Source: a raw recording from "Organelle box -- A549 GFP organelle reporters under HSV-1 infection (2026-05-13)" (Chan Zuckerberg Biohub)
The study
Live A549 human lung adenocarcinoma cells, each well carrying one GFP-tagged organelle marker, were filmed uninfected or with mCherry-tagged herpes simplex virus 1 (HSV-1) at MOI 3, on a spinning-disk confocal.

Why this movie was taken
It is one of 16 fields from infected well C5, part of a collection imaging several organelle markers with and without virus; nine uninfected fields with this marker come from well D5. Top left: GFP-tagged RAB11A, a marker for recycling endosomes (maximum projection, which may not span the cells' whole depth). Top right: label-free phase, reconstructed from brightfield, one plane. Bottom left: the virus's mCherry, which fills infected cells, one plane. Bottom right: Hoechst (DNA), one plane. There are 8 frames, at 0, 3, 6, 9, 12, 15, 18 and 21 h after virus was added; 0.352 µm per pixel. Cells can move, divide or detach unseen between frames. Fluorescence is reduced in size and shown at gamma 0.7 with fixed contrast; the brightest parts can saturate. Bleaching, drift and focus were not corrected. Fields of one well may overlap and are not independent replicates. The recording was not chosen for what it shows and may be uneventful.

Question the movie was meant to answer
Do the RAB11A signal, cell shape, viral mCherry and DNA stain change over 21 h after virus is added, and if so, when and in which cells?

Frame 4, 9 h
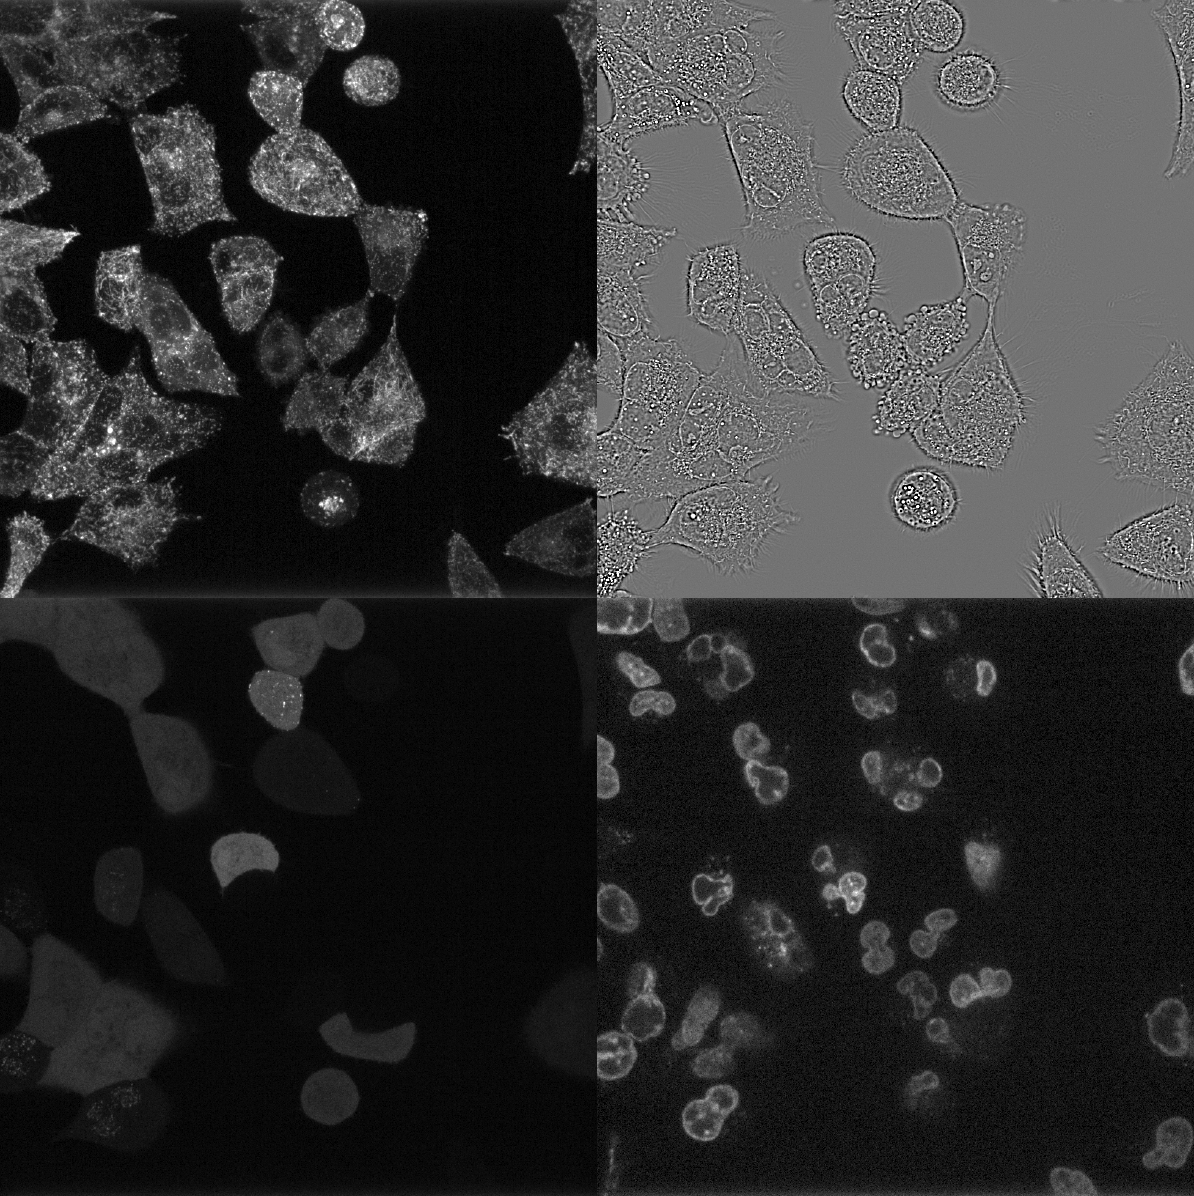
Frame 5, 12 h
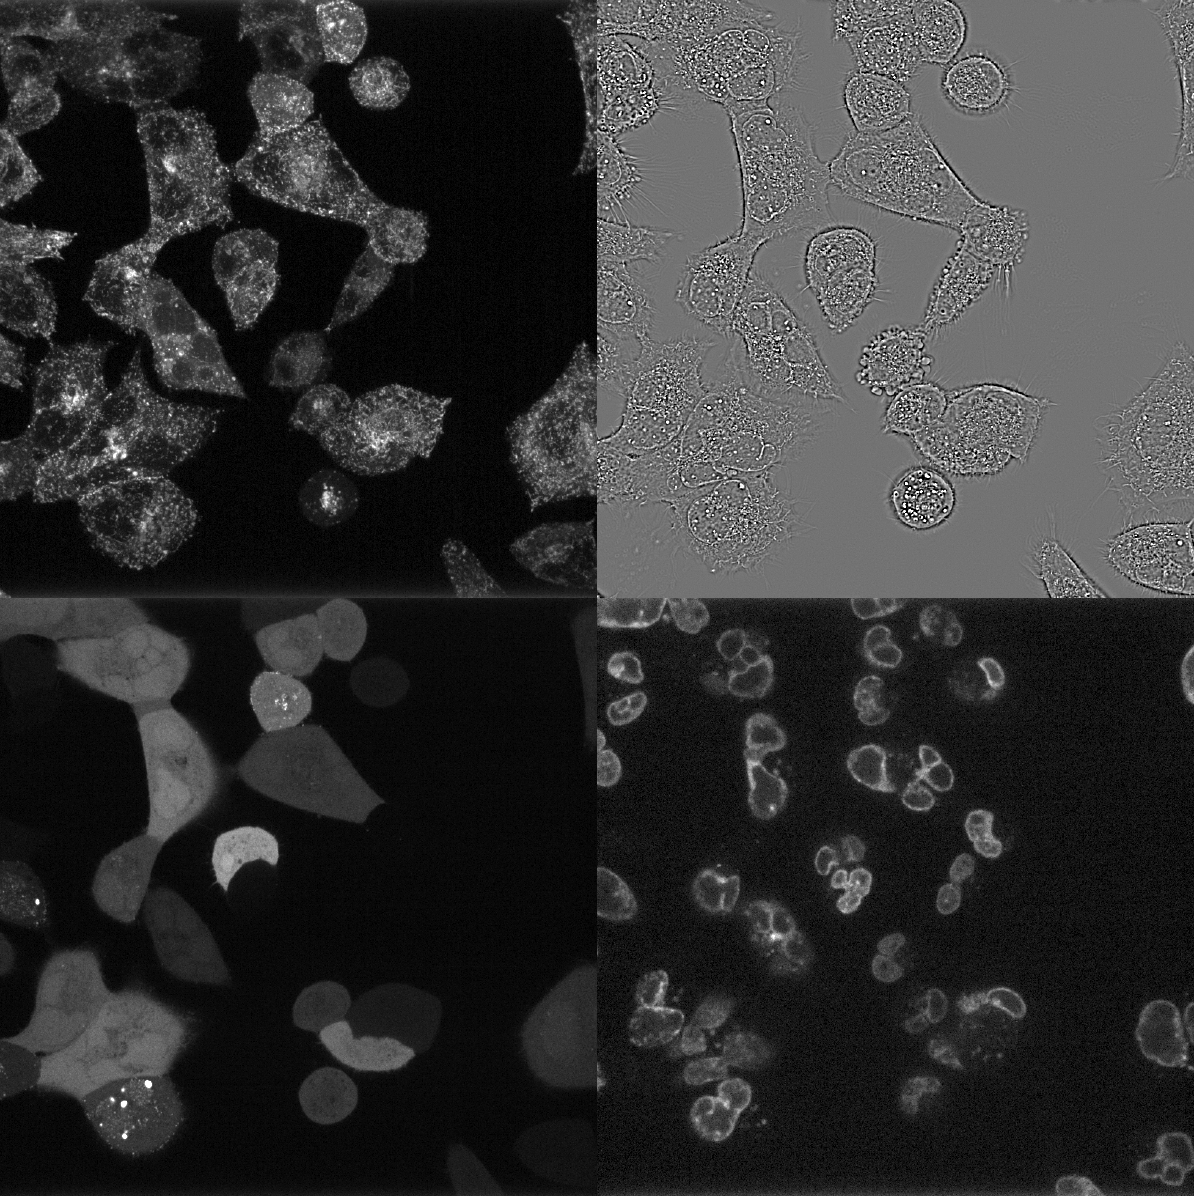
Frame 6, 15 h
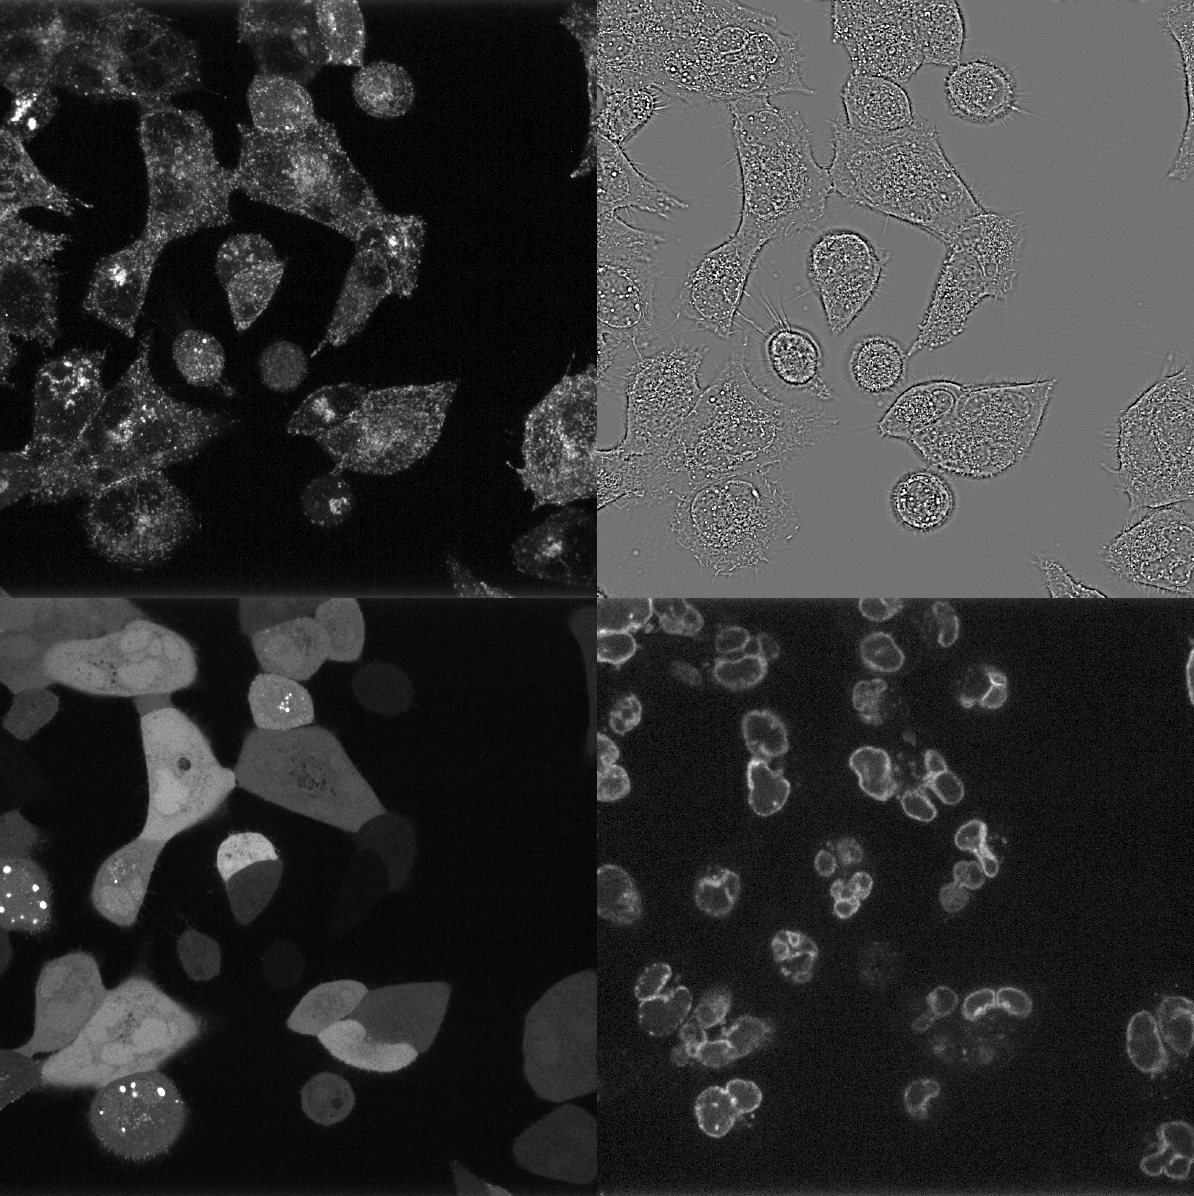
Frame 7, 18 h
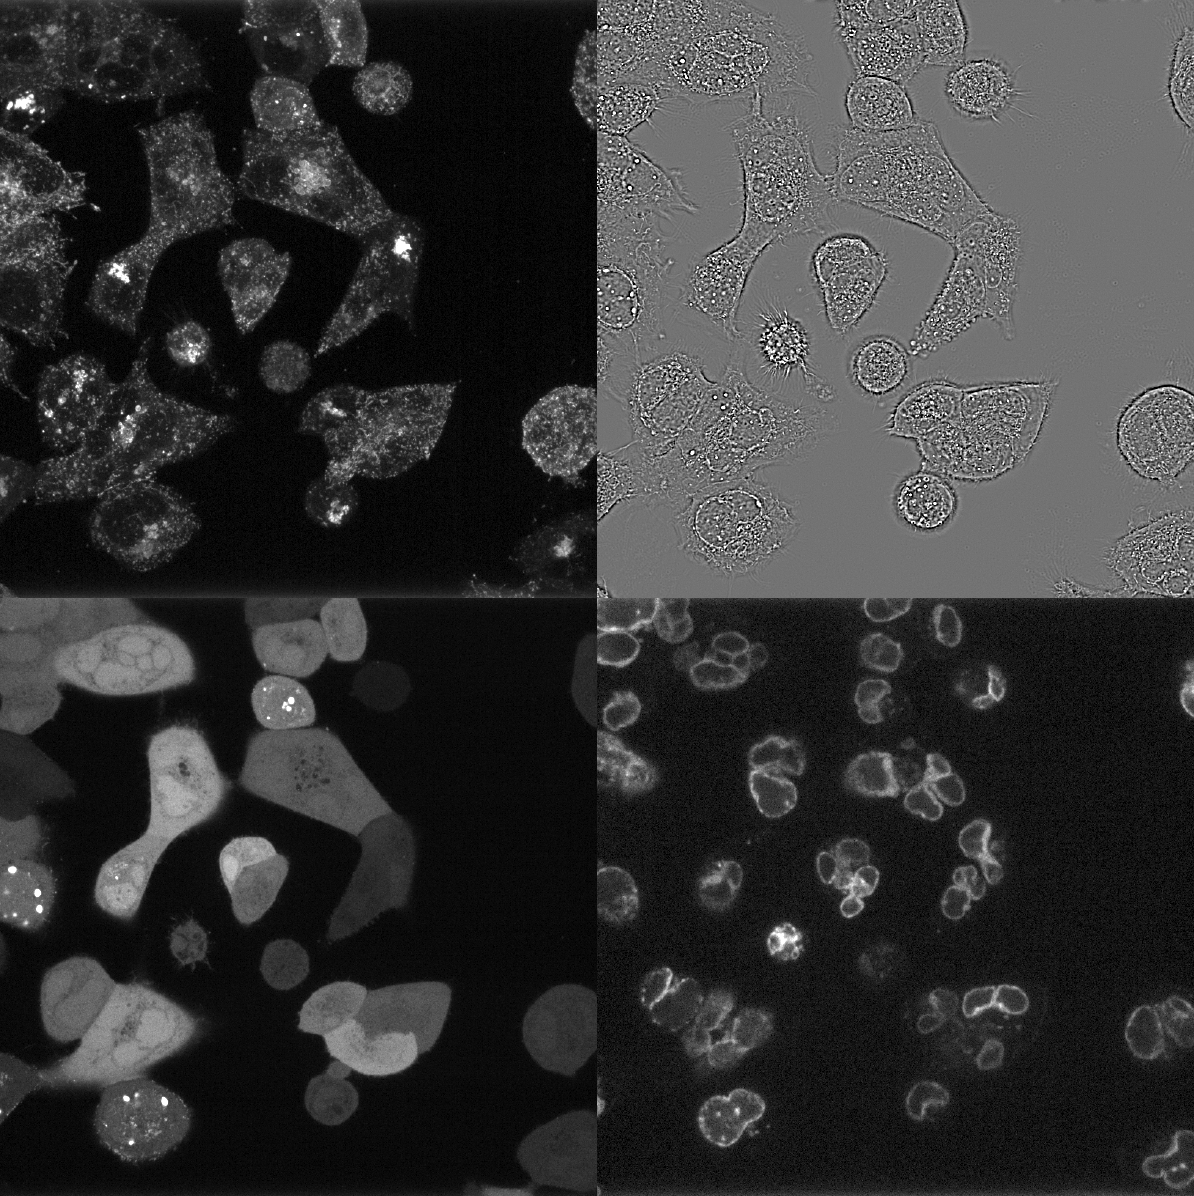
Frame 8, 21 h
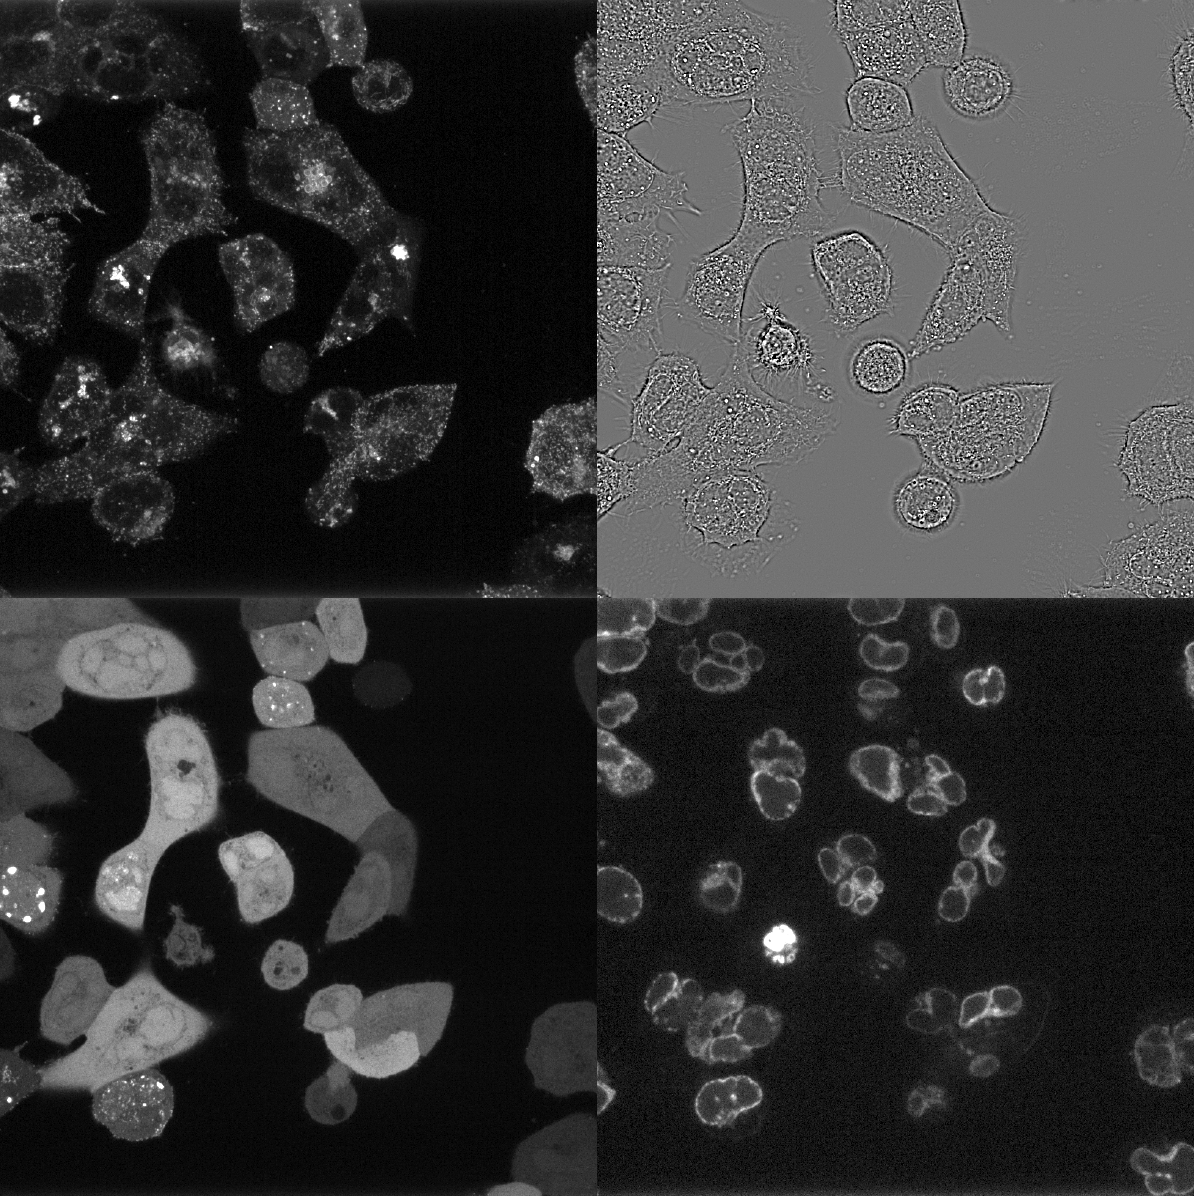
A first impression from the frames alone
RAB11A gathers into rings around mCherry-excluding vacuoles near the nucleus. RAB11A condenses beside a cluster of small compartments that exclude mCherry, and in the clearest cell it resolves into rings by 18 h that persist at 21 h. This suggests swollen or fused recycling endosomes rather than just puncta drawn together. Other work links Rab11 to HSV-1 envelopment, so these could be assembly membranes, but stalled recycling or vacuolation from stress fit equally well. RAB11A is a projection and mCherry a single plane, which limits their alignment.

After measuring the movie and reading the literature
RAB11A membranes ring some holes in infected cell
In one herpes-infected lung cell the recycling-endosome marker RAB11A forms a patch between the nuclei that shows ring-like outlines by 18 hours, 3 of them over the cell's 17 detected holes in viral fluorescence, but measurements did not show that RAB11A is brighter at the rims than in the middle.

The decisive test, RAB11A in single planes, could not be run, and the substitute rim test failed: RAB11A was not brighter around than at the centre of mCherry holes in any of 16 cell-frames. What remains is narrower than the first reader's claim.

In one infected cell, RAB11A forms a patch among the nuclei. Contrast over the cell-sized box rises from 2.1 at 9 h to 5.5 and 5.8 at 18 and 21 h, because the surroundings dim; mean signal in the core falls, and contrast was already 3.0 at 3 h. Smooth closed outlines, about 3–4 µm across by eye, appear in the patch at 18 and 21 h. At 18 h, three of 17 mCherry holes lie under visible outlines, though only one of the three has a clear rim in its profile. mCherry darkness correlates with RAB11A at 18 h (0.35; null maximum 0.25), but not above null at 12, 15 or 21 h, and one clear 21 h ring contains ordinary mCherry. Across four holed clusters, correlation beats null in 2 of 13 cluster-frames; RAB11A is raised at or near holes in 7 of 16 cell-frames. RAB11A thus tends to sit by holes; that it bounds them is visual.

A maximum projection can stack separate puncta into false rings, and can also fill real rings; pairing it with one mCherry plane weakens either reading. Hole averaging can also hide a minority of true rings.

Two of two uninfected fields show no rings by eye, but do show bright perinuclear spots and filaments. C5_10 has one cell with larger RAB11A bodies that hold mCherry, perhaps wrapped cytosol; C5_6 has unmeasured filled blobs; C5_0 has no clear rings. All infected fields share one well. Ring detectors failed on visible rings and decide nothing.

Swollen or fused recycling endosomes are the best reading, at about even odds. General vacuolation and projection of crowded puncta remain live. Viral cause, assembly function and blocked recycling are untested.

No paper accompanies the archive. The nearest opened work, PMC7948757, already shows juxtanuclear endosome gathering in HSV-1; PMC8262985 links Rab11 to envelopment, and PMC9124743 shows Rab11 compaction in a coronavirus. Gathering is expected; only the RAB11A outlines over holes in one cell are left as possibly new, and PMC9262197 was not opened. The archive's GFP stacks would settle the ring question.

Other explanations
1) General vacuolation, lysosomal swelling or stress from late infection, with RAB11A near or recruited to the vacuoles (about 25%). For: the cell at (185,180) has large dark bodies with lower GFP at 15 h (0.10 at centre, 0.16 outside, 3 holes); rounded cells carry holes. Against: in that same cell GFP is higher at holes by 21 h, and 7 of 16 cell-frames show GFP raised at holes. Cannot be separated without markers.
2) Projection illusion: crowded puncta over many planes read as rings (about 20%). For: 0 of 16 rim tests, weak rim scores, GFP projection compared with one mCherry plane. Against: smooth closed outlines, coincidence with an independent channel at 18 h.
3) Viral assembly compartment made of recycling membranes (about 5%): consistent with the literature, untested here as no virion or glycoprotein is labelled.
4) Saturation or channel offset: unlikely; <=0.12% saturated pixels from 6 h, correlation peak about one pixel from zero at 18 h.

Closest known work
Nearest opened, PMC7948757 (passages): stage-resolved live/SIM imaging of HSV-1; early endosomes gather juxtanuclearly at gC-rich compartments, Rab4a is found in the assembly compartment, later dispersal. Same: juxtanuclear endosome gathering. Differs: passages read show no RAB11A series or mCherry-excluding rings. Left as new: only the ring-like RAB11A outlines over holes, in one cell.
PMC8262985 (opened at passages): HSV-1 envelopment uses recycling membranes, Rab5 and Rab11 needed; CHMP4C loss causes tubulated recycling endosomes. Differs: tubules after depletion.
PMC9124743 (opened at passages): coronavirus IBV compacts the Rab11 compartment with loss of peripheral signal; M and Rab11 together in vesicular and vacuolar structures. Differs: virus and cell.
Not opened: PMC9262197 (soft X-ray tomography of organelle remodelling in HSV-1, may describe enlarged vesicles, so novelty is not secured); PMC4345966 (Rab6 and HSV-1 envelopment); PMC8398575, PMC11760598, PMC11853475 (cytomegalovirus recycling-compartment remodelling).

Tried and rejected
Annulus ring detector: marked background noise, missed rings visible by eye, counts similar in infected and control fields. Ring-score optimiser: drifted to gaps between puncta; nulls as high as rings, in control bright regions too (medians 1.42–1.56, 90th percentile 1.84–2.08). Both failed their positive control, so they show neither presence nor absence. Patch area: 3.4–7.6% of GFP-positive area at 15–21 h in infected fields, 1.4–2.1% in controls; but infected fields already had 2.3–3.1% at 0 h (controls 1.8–2.7%), and it marks rounded-cell edges and ordinary perinuclear clouds. Pooled hole-centred GFP: raised near holes, slight peak off-centre at 15–21 h in the main movie, but holes include nuclear and edge dips; peaks are central at 9–12 h and mixed elsewhere. Checks gave no result.

